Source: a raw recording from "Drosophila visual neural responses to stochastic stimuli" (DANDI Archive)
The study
The authors altered ion channel expression in single cell types of the fly's motion-detection circuit and asked how the timing of excitatory and inhibitory inputs sets the speed tuning of motion detection. Mi1 neurons are excitatory medulla inputs to T4, the direction-selective cells for light edges.

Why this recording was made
It is one of many two-photon sessions recording the visual responses of identified neurons in control and manipulated flies. This is a living female control fly with no manipulation listed (Mi1_GC6f); other files show Mi1 with overexpression of the potassium channel slowpoke. Mi1 neurons in the optic lobe carry GCaMP6f, which brightens as calcium rises (excitation 930 nm). There is one grayscale fluorescence panel. Visual stimuli were used in the session, but what was shown during this clip is not stored. The clip covers 0 to 59.69 s (raw frames 5689-6468 of 10105), with 4 raw frames averaged per movie frame, about 0.31 s apart at the stated 13 Hz (a 3 Hz header is taken as an error). Contrast is fixed, with 1 px smoothing and gamma 0.9. Stored frames appear already motion-corrected, so black margins and jumps may occur; bleaching is uncorrected. Horizontal stripes or uniform flicker are probably stray stimulus light. Scale is not recorded; orientation may be rotated or mirrored. The clip was not chosen for its content and may be uneventful.

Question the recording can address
Does GCaMP6f fluorescence in Mi1 neurons of a control fly change over this minute and, if so, where and when?

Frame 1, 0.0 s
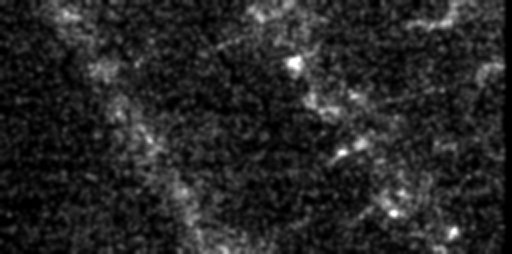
Mi1 neurons run through the fly's medulla as repeated columnar cells, roughly one per point in visual space, and carry brightness-increase signals to T4. In other work, the lamina neuron L1 hyperpolarizes to light and releases less inhibitory glutamate, so Mi1 depolarizes, with GABA receptors also shaping the response [PMC6845231]; calcium then enters, and Mi1 releases acetylcholine onto T4 dendrites in layer M10. T4 compares this input with differently timed excitation and inhibition from neighbouring columns, so the time course of Mi1's response helps set speed tuning. The wider study perturbs that timing with slowpoke, a potassium channel; this fly supplies the unmanipulated reference.

Here the Mi1 arbors form two oblique bands, one diffuse and nearly continuous, the other broken into compact bright varicosities, with further processes beyond it. Fine neurites cross the spaces between them, as expected for columnar axons linking layers. Mi1 receives input in M1 and M5 and sends output in M9/10 [PMC6845231]. In other Mi1 recordings with this layout, cell bodies lie beside the band that matches the diffuse one, so the diffuse band is probably M1, the clumped band M5, and the processes beyond it head toward M9/10. Calcium here would then report mainly input arbors, not terminals on T4.

Most arbors are dim, while a few varicosities in the clumped band stand out. One frame cannot say whether these hold more calcium, more GCaMP6f or simply more membrane in focus, so it serves as a starting level, not evidence of a response.

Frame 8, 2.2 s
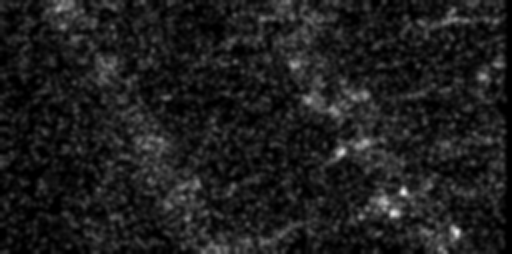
Calcium in Mi1 probably falls across many columns over this interval. Both arbor bands brighten slightly at 0.3 s, dim clearly by 1.2 s and stay low through 2.2 s. The shared drop fits Mi1 cells losing excitation together, for instance after a wide-field brightness decrease or as a response to light wanes: L1 would resume its inhibitory glutamate release, calcium entry would slow, and pumps would clear what remains. GCaMP6f unbinds calcium over a few hundred milliseconds, fast enough to report this. The stimulus is unknown, so that cause is a guess.

The fall is uneven. The brightest varicosity at the start loses most of its signal, while the cluster farther along the same band remains bright, perhaps because its columns view a different part of the scene. However, neurites also change outline between frames, so a small focus shift could contribute to the dimming. The first frame may therefore have caught an elevated state, and should not be taken as a resting baseline.

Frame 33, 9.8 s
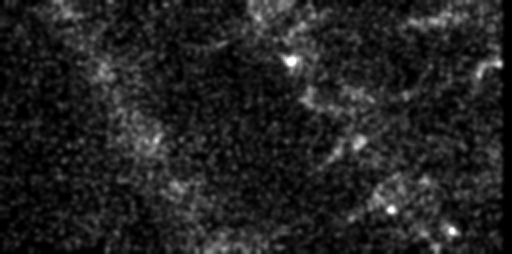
Calcium in Mi1 probably stays low until about 5 s, recovers to an intermediate level, and then climbs locally at 9.8 s. Both arbor bands are faintest from 2.5 to 4.9 s, rise by about a third at 5.2 s and hold that level to 9.5 s. At 9.8 s the further gain is mainly in the large varicosity and in the neurites beyond the clumped band; the diffuse band changes little. A shared recovery fits renewed excitation: if the scene brightened, L1 would release less inhibitory glutamate, Mi1 would depolarize, and calcium would enter through voltage-gated channels. Bleaching cannot produce a rise.

The recovery is uneven. The large varicosity climbs only from 9.2 s and becomes very bright at 9.8 s, whereas the varicosity at the far end of that band peaks near 8.0 s and is already fading by 9.8 s. Columns may be viewing different parts of the scene. GCaMP6f follows calcium within a few hundred milliseconds, so the seconds-long low phase probably reflects weak drive rather than slow indicator. Still, arbor outlines sharpen and change as they brighten, so refocusing may contribute.

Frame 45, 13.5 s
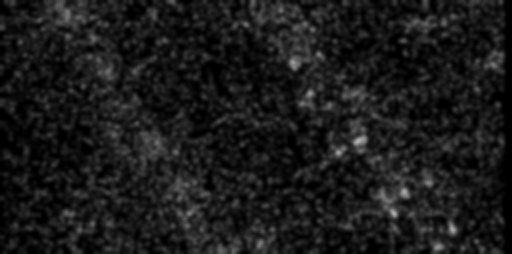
Calcium in Mi1 rises to a peak and then falls across many columns, completing a second excursion like the one that ended near the start. The diffuse band and the neurites beyond the clumped band are strongest at 10.5 s. A pair of adjoining varicosities in the clumped band stays brightest through 11.1 to 11.7 s, and nearly all arbors have dimmed by 13.5 s. This return to a low level after recovery argues against bleaching and fits excitation that came and went.

The diffuse band loses more than half of its gain within 0.6 s, close to GCaMP6f's own decay, while the clumped band takes about two seconds more. Drive from L1 and other inputs to those columns may wane gradually, or calcium may clear slowly from the varicosities. The later peak in the pair may mean its columns saw brightening later, or that local calcium handling differs. Focus remains a rival: a neurite beyond the clumped band appears sharply at 10.5 s and blurs by 11.1 s, and the pair changes outline, so these peak times are approximate.

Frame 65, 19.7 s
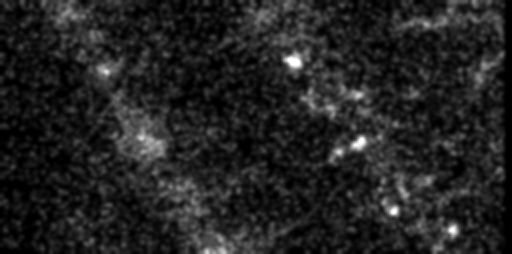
Mi1 calcium stays low for several seconds and then rises strongly in both bands within a single 0.3 s step at 19.7 s. Before that, at 16.6 s, several varicosities of the clumped band brighten together while the diffuse band barely changes. Most of this gain, including the pair's, is gone by 16.9 s, but the two varicosities farther along stay bright until 17.5 s and dim by 18.8 s. At 19.7 s nearly the whole set is bright again, with a compact patch of the diffuse band and the neurites beyond the clumped band.

The pair's loss within one frame weakens my earlier suggestion that calcium clears slowly from varicosities, although so brief a gain could itself be partly focus. If real, it was weak excitation, visible mainly in varicosities, where small volume and perhaps dense calcium channels magnify entry. The rise at 19.7 s probably reflects stronger drive, possibly a brightening across many columns. The same varicosities recur in place, supporting calcium changes, although shifting neurite outlines leave focus a partial alternative.

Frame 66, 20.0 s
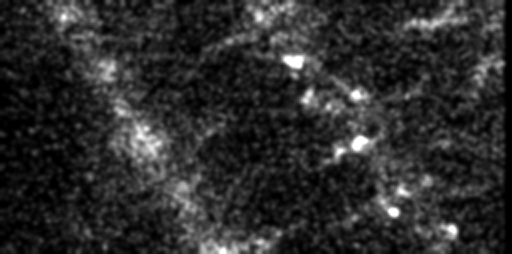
Mi1 calcium keeps climbing across many columns, so the second, stronger excitation had not yet peaked at 19.7 s. Within about 0.3 s the diffuse band strengthens along most of its length, the clumped varicosities broaden and several dim ones join them, and the neurites beyond the clumped band brighten. GCaMP6f can rise this fast, so continued depolarization with calcium entry through voltage-gated channels is plausible. The wide spread suggests input shared by many columns, probably L1 releasing less glutamate as the scene brightens. The varicosities that were already brightest are near the display limit, so the larger apparent gain in the diffuse band need not mean that its layer responds later.

Focus probably contributes as well. The compact patch of the diffuse band changes from a smooth haze with one bright point to branched strands, and a thin neurite appears between the bands. Calcium alone should brighten existing arbors without rearranging them, so the size of this rise is uncertain.

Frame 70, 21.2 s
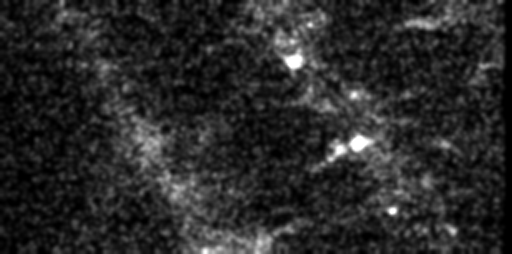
Mi1 calcium peaks and then falls part of the way across many columns, as the excursion that was still climbing at 20.0 s passes its maximum. The compact patch of the diffuse band is strongest at 20.3 s, weakens slightly at 20.6 s, loses much of its signal by 20.9 s and then holds at an intermediate level, still well above the earlier low phase. The smaller varicosities at the far end of the clumped band also weaken. A drop this fast is near GCaMP6f's own decay, so calcium entry probably slowed abruptly but did not stop. In other work Mi1 answers a sustained light step with just such a transient that decays within 2 s to a plateau [PMC6845231], though whether light stays on here is unknown.

The adjoining pair and the large varicosity nearer the other end stay bright. They may retain calcium longer or belong to columns still being driven, but because they sit near the display limit, a partial fall could be hidden. The pair and its attached neurite keep their outline while the diffuse band dims, which argues against focus loss across the whole field, although a tilt between layers remains possible.

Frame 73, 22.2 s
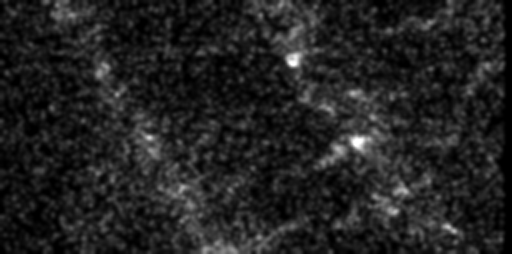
Mi1 calcium leaves its plateau and begins a second, later fall shared by both bands. The smaller member of the adjoining pair first strengthens at 21.5 s, and both members stay bright through 21.8 s. At 22.2 s the pair and the large varicosity dim together, and the diffuse band, which had held an intermediate level since about a second earlier, drops in the same frame. The small far-end varicosity weakens from 21.8 s. The pair is still well above its low level at 22.2 s, so the excursion is not yet complete.

The common timing favours excitation that continued until about 21.8 s and then waned in many columns, over calcium merely lingering in a few varicosities, the alternative I left open at 21.2 s. As drive ended, voltage-gated calcium entry probably slowed and pumps began clearing both layers. The cause could be a brightness decrease acting through L1, but the stimulus is unknown.

Display saturation may have hidden the start of the varicosities' fall, and because the pair's neurite blurs as it dims, focus may exaggerate its size.

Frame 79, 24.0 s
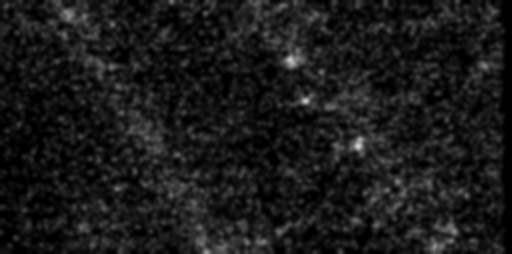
Mi1 calcium finishes its fall and settles into another low phase across both arbor bands. The adjoining pair holds about the same level at 22.2 and 22.5 s, then declines through 22.8 s to a low level by 23.1 s, while the large varicosity falls steadily over the same second. Excitation probably waned over about a second as voltage-gated calcium entry subsided and pumps cleared the rest; the diffuse band was near its floor by 22.8 s, so the pair emptied last. The pair and a small far-end varicosity look more compact at 22.5 s, probably from a focus change, because their signal barely rises.

From 23.1 to 24.0 s the diffuse band remains a faint haze, while the pair and the large varicosity keep a modest signal that flickers without a trend. That remainder may reflect more GCaMP6f or membrane there, or higher resting calcium. The strongest peaks, near 10.5 and 20.3 s, could reflect a repeating stimulus, but two peaks cannot establish a rhythm, and the weaker rise at 16.6 s does not fit simply.

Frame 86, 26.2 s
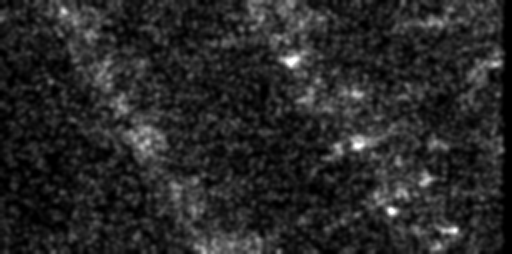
Mi1 calcium probably leaves the low phase and rises modestly across many columns. By 24.9 s both arbor bands and the neurites beyond the clumped band are brighter, and varicosities toward the far end of the clumped band, faint at 24.0 s, stand out. The gain builds through 25.5 s and, after a brief dip, is greatest at 26.2 s. Renewed excitation shared across columns is a plausible cause, with depolarization opening voltage-gated calcium channels, but the diffuse band gains only about a third as much as at 20.3 s, so the drive was probably smaller or less synchronous.

The dip at 25.8 s affects both bands for one frame. It could be a brief loss of drive, but is as likely focus or flicker. Focus clearly matters at 24.3 s, when the compact varicosities blur while a neurite between the bands sharpens. The return of those varicosities is therefore weaker evidence than the sustained gain in both layers. A rise only five to six seconds after the 20.3 s peak also weakens the idea of a simple ten-second rhythm.

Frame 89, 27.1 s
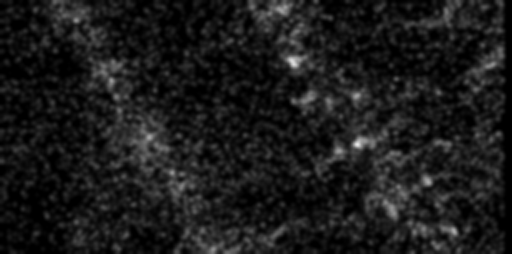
Mi1 calcium probably passes the top of its modest elevation at 26.2 s and declines. The diffuse band fades gradually over the next four frames, while the large varicosity and the bigger member of the adjoining pair stay fairly bright until 26.8 s and dim at 27.1 s, when the compact far-end varicosities also fade. Waning excitation with pump clearance could explain this, as the diffuse band again leads the varicosities. Background away from the arbors was raised at 26.8 s and drops at 27.1 s, so stray light exaggerates that last step without accounting for all of it.

Focus explains some local changes better than calcium does. The pair's smaller member is replaced by a thin neurite at 26.5 s, is nearly lost at 26.8 s and reappears at 27.1 s, just as the larger member weakens. At the far end, a compact varicosity becomes a branched haze, as if a neighbouring depth had come into view. The smaller member's brief gain at 21.5 s is therefore weaker evidence of local excitation than I suggested.

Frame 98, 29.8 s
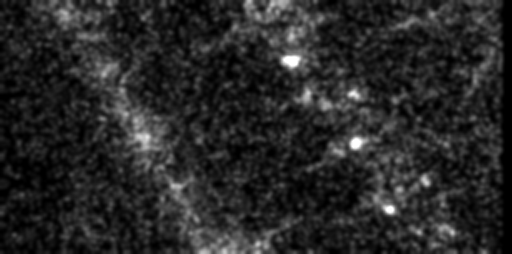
Mi1 calcium finishes the decline suggested at 27.1 s, stays low, then rises abruptly across many columns. Both arbor bands are faint from 27.7 to 29.2 s. The diffuse band and the neurites beyond the clumped band begin brightening at 29.5 s, when the large varicosity has hardly changed; at 29.8 s it, the larger member of the pair and a far-end varicosity become very bright as the diffuse band strengthens further along much of its length. Shared excitation, probably through reduced glutamate release from L1, would depolarize the cells and open calcium channels fast enough for this step. The diffuse band's lead of about 0.3 s is one frame, too little to rank the layers.

Strong rises have now appeared near 9.8, 19.7 and 29.8 s, and the clip opened near a maximum. I was too quick to doubt a ten-second rhythm at 26.2 s; a repeating stimulus is now plausible, with the smaller rises as extra responses or focus effects. The gap between bands brightens little, arguing against stray light, but one far-end varicosity dims as others sharpen, so focus may contribute.

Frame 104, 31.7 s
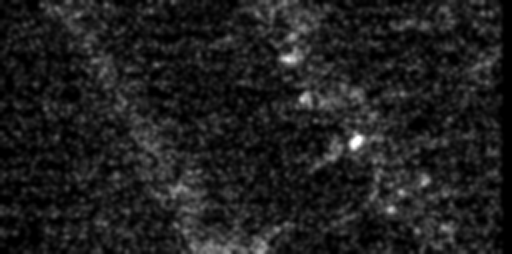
Mi1 calcium peaks and then falls across many columns, completing the excursion that began at 29.5 s. The diffuse band and the neurites beyond the clumped band are strongest at 30.2 s and fade from 30.5 s. The varicosities fall later: the large one stays bright through 30.8 s, two smaller ones beyond it are strong at 30.8 s and fade by 31.4 to 31.7 s, and the larger pair member, strongest around 30.8 to 31.1 s, is still bright at 31.7 s. Excitation probably wanes over about a second as calcium entry slows and pumps clear the rest.

Peaks near 10.5, 20.3 and 30.2 s strengthen the case for a repeating ten-second stimulus. The pair outlasted the diffuse band in each cycle, so the order may reflect slower calcium handling in those varicosities or later drive to their columns. Display saturation may exaggerate the lag in the brightest varicosities, but less so in the two smaller ones. A thin process sharpens beside one at 31.4 s, so focus still blurs exact timing.

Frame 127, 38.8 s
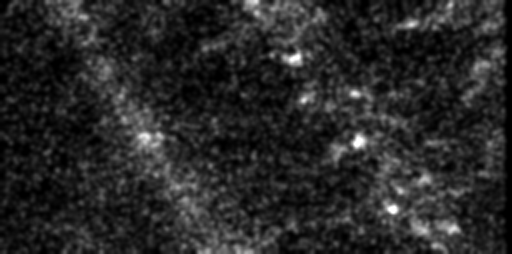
Mi1 calcium completes its fall, stays low, rises weakly and briefly, and then rises strongly across many columns. The larger pair member loses most of its signal by 32.9 s, and both bands are faint from about 33 s. At 36.6 s both bands, the large varicosity, the pair and the far-end varicosities all gain modestly, and most have faded again by 37.2 s. By 38.8 s the large varicosity, the pair, the far-end varicosities, the diffuse band and the neurites beyond the clumped band are all bright. Shared depolarization, probably through reduced glutamate release from L1, would reopen voltage-gated calcium channels in these cells together. Background away from the arbors jumps at 38.5 s, so stray light inflates the apparent onset there, but the arbors at 38.8 s rise much further than the background.

This fourth strong rise supports repeating drive, but it is already well developed about a second before a strict ten-second schedule would predict, so the period may be looser than I suggested. The far-end varicosities stand out most at 36.6 s, so their columns may respond better to weak drive. However, the pair thins into a neurite-like outline at 37.5 s before sharpening, so focus could contribute to that difference and to the rise's size.

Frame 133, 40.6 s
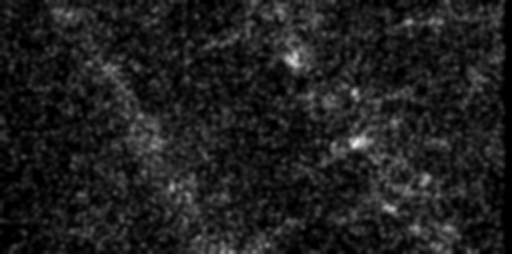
Mi1 calcium peaks at 39.4 s and then falls across many columns, so the excursion was still building at 38.8 s. At the peak both arbor bands and the neurites beyond the clumped band are strong; by 39.7 s the diffuse band and the larger pair member have dimmed together, and by 40.0 s most far-end varicosities are faint. Excitation probably ended for many columns at once, letting calcium entry slow and pumps clear the rest. The large varicosity stays bright through 40.3 s before weakening, perhaps because its columns are driven longer or clear calcium more slowly.

The pair's fall beginning alongside the diffuse band weakens my idea at 31.7 s of a consistent lag there, although it keeps a modest signal. Peaks near 10.5, 20.3, 30.2 and 39.4 s still suggest repeated drive at intervals of roughly nine to ten seconds. The brief dip at 39.1 s probably reflects focus, because fine strands replace the diffuse band's haze while the pair blurs.

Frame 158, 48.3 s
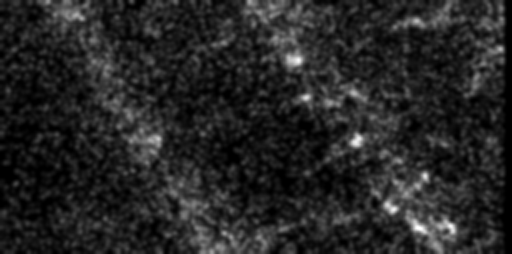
Mi1 calcium finishes its fall, reaches a low near 44.3 s, then recovers in two steps across many columns. The larger pair member is already below half of its peak by 41 s but keeps a modest signal until about 43.4 s, while the diffuse band is weak. Both bands rise at 45.8 s to a small maximum near 46.2 s, sink at 47.1 s and brighten again by 48.3 s, most strongly in the large varicosity, the pair and the far-end varicosities, with the neurites beyond the clumped band. Renewed shared excitation probably reopened voltage-gated calcium channels, and the dip suggests two separate bouts of drive rather than one slow climb.

Smaller rises also preceded the strong ones, near 16.6, 25 to 26 and 36.6 s. They may therefore belong to the repeating stimulus, rather than being incidental as I implied at 29.8 s; a weaker brightening followed by a stronger one could produce them. The gap between bands stays dark at 48.3 s, arguing against stray light, but the far-end varicosities sharpen, so focus may enlarge their gain.

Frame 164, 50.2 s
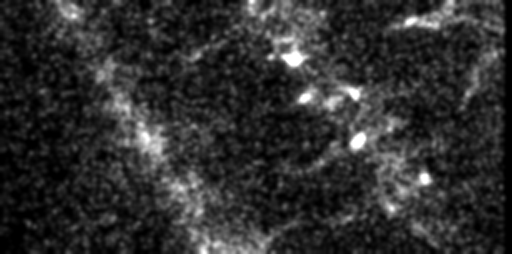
Mi1 calcium first falls back and then rises abruptly across many columns, so the recovery at 48.3 s was not yet the strong excursion. Both arbor bands dim from 48.6 s and stay at a lower level through 49.5 s. At 49.8 s the large varicosity, the two smaller ones beyond it and the larger pair member brighten together, and by 50.2 s they are stronger still, with the diffuse band and the neurites beyond the clumped band. Rapid shared depolarization, probably through reduced L1 glutamate release, would open calcium channels fast enough for this climb. The gap between bands brightens somewhat, probably from out-of-focus Mi1 neurites, but the field outside the arbors does not, which argues against stray light.

This strong rise comes about ten to eleven seconds after the 39.4 s peak, and a smaller one again precedes it, supporting two-part repeating drive. The outermost far-end varicosities, prominent at 48.3 s, are faint at 50.2 s while a neighbour becomes bright. Their columns may prefer the weaker phase, but thin neurites also sharpen, so focus is an equally good explanation.

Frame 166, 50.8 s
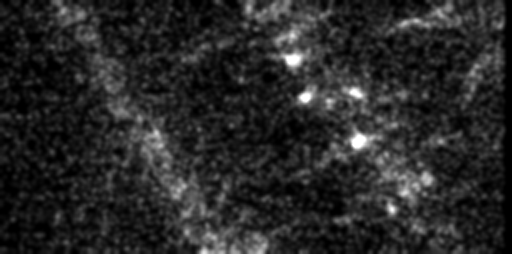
Mi1 calcium starts to fall in the diffuse band while the main varicosities of the clumped band stay high, so the excursion probably peaked near 50.2 s. The diffuse band's bright patch is already weaker at 50.5 s, and the band is dimmer along most of its length by 50.8 s, when the neurites beyond the clumped band have begun to fade. Excitation may be waning, with less calcium entry letting pumps lower the level first in fine arbors, whose large surface for their volume favours clearance.

The larger pair member, the large varicosity and the two smaller ones beyond it remain bright. The pair has now outlasted the diffuse band in four of five strong excursions, so I gave the 39.4 s exception too much weight; slower local clearance or longer drive could explain the lag, though display saturation may hide a partial fall. The bright far-end varicosity turns into a thin strand and then a haze, so its loss is probably partly focus.

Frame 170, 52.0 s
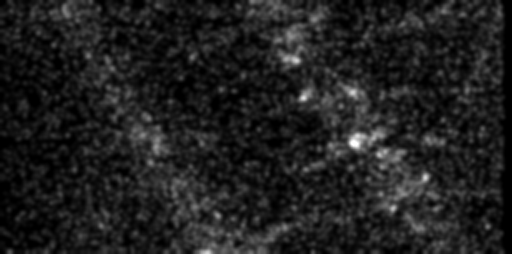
Mi1 calcium now falls in the clumped varicosities too, so the strong excursion that peaked near 50.2 s is ending across both bands. The large varicosity, the two smaller ones beyond it and the larger pair member stay high through 51.4 s. The large one weakens by 51.7 s and the smaller two by 52.0 s, while the pair member loses signal but remains the brightest. Shared excitation has probably waned, so less calcium enters and pumps clear the rest.

The diffuse band, after its early partial drop, holds a modest signal until 51.4 s before sinking, and the neurites beyond the clumped band are still distinct at 51.1 s. The final fall therefore starts within a frame or two in both bands, which is weaker evidence that fine arbors clear calcium faster. The pair's slow exit again fits longer local drive or slower clearance, although saturation may hide its early fall. The large varicosity flattens as it dims, so focus may contribute there.

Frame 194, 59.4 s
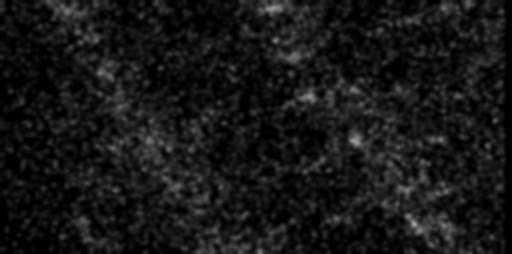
Mi1 calcium finishes its fall, stays low, and then rises weakly across many columns before sinking again. Most clumped varicosities are faint by 53.2 s. At 55.1 s both bands, the large varicosity, the pair and the neurites beyond the clumped band brighten together for about two frames, and from 55.7 to 56.9 s a smaller gain lingers in the diffuse band's patch and the far-end varicosities. Both bands are dim again from 57.5 to 59.4 s. Weak shared excitation could admit a little calcium before pumps clear it. Stray background is raised at 54.8 and 56.6 s but ordinary at 55.1 s, so it does not explain the small peak.

Its timing, about five seconds after the 50.2 s peak, resembles the earlier weak rises and modestly supports two-part repeating drive. No strong excursion has begun by 59.4 s, but with intervals of nine to eleven seconds one may simply not be due yet.

The larger pair member keeps a modest signal through most of the low phase, consistent with more GCaMP6f or membrane there. It becomes very faint from 58.2 to 58.8 s while the two smaller varicosities look sharp at first, then returns, so focus probably explains part of that loss.

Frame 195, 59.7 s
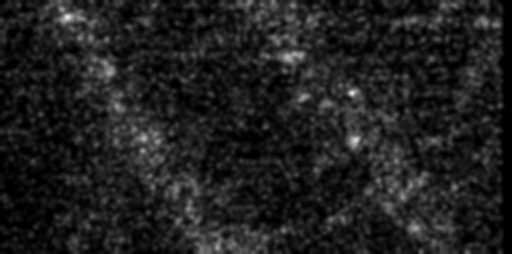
Mi1 calcium may be starting to rise as the clip ends. Within 0.3 s the diffuse band brightens along much of its length, the large varicosity and several compact varicosities midway along the clumped band strengthen, and background away from the arbors rises only slightly, which argues against stray light. Renewed depolarization admitting calcium could do this, and at about 9.5 s after the 50.2 s peak it falls when the next strong excursion would be due. It reaches only the level of the earlier weak rises, though, and one frame cannot separate an onset from flicker. Varicosities at the far end of the clumped band do not join in, and the diffuse band resolves into short branched strands, so a focus shift could account for some of the gain.

Over the minute, Mi1 fluorescence rose strongly across both bands five times, near 10.5, 20.3, 30.2, 39.4 and 50.2 s, with weaker rises between, after opening near a comparable peak. Recurrence without steady decline favours repeated shared drive over bleaching, but without the stimulus record its cause remains a guess. Single varicosities drifted more slowly: some far-end ones and the pair's smaller member faded while neighbours strengthened, as a gradual focus shift would produce.

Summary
Mi1 neurons relay brightness increases through the medulla to T4. In other work, light reduces glutamate release from L1, so Mi1 depolarizes, with GABA receptors also shaping the response [PMC6845231]; calcium enters, and acetylcholine released onto T4 contributes excitation whose timing shapes speed tuning. Here Mi1 arbors form a diffuse band and a band of clumped varicosities, with neurites beyond it. Cell bodies flank the matching diffuse band in other flies with this layout, so the two are probably the input layers M1 and M5, and the terminals on T4 probably lie outside the field. The clip opened at a peak (0.3 s), about as high as some later ones, that fell by 1.2 s. Calcium then rose strongly across both bands five times, peaking near 10.5, 20.3, 30.2, 39.4 and 50.2 s, with low phases between. Weaker rises appeared near 25 to 26, 36.6, 46.2, 48.3 and 55.1 s, and for a single frame at 16.6 s. Strong rises mostly developed within about a second; falls took one to a few seconds, with some varicosities last. A repeating visual drive shared by many columns is the likeliest cause, but the stimulus is unknown. The faint brightening at 59.7 s remains ambiguous.

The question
Partly answered. Mi1 fluorescence clearly changes: both bands and the neurites beyond them are bright at 10.5, 20.0 to 20.3, 30.2, 39.4 and 50.2 s, and dim near 4.6, 13.5, 23.1 to 24.0, 27.7 to 29.2, 33 to 36, 44.3 and 53.2 s. Above background, the diffuse band roughly doubles to triples at strong peaks. The largest changes are in the large varicosity, the adjoining pair and the diffuse band's compact patch. Bleaching cannot explain repeated rises, and the low level of the diffuse band does not decline over the minute. Stray light does not explain the strong rises either, because they remain after subtracting the field outside the arbors; it does flicker, notably at 38.5 s. Focus shifts, visible as changing outlines at 24.3, 37.5 and 58.2 s and as a slow exchange of brightness among varicosities, and display saturation make sizes and exact timing uncertain. The clip cannot establish the cause or any effect of slowpoke.

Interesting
Strong excursions recur every nine to eleven seconds, usually with a weaker rise five to seven seconds after each. In other work Mi1 was tested with 5 s light and 5 s dark full-field flashes, a ten-second cycle [PMC13211874], but Mi1 returned to baseline at light offset there, so the weak phase would need another cause. A two-part stimulus, or spontaneous or state-dependent activity, is possible. I am fairly confident of the recurrence, less so of the weak phase. Two other control clips lack such a regular series: one varies irregularly and one barely changes. Aligning traces to the stimulus log and recording in darkness would separate these explanations.

The larger pair member outlasts the diffuse band by one to two seconds in four of five excursions. Slower local calcium clearance or longer drive to its column is possible; confidence is low to moderate because of saturation and focus. Unsaturated raw traces, a calcium-independent red marker and full-field flashes would test this.

Some far-end varicosities stand out during weaker phases (36.6 and 48.3 s), and the outermost are faint at the strong 50.2 s rise. Their columns may view a different part of the scene or respond to a different phase. Confidence is low, because one of them brightens and others fade gradually over the whole minute, as expected if the focal plane drifts. Receptive-field mapping with volumetric imaging could decide.

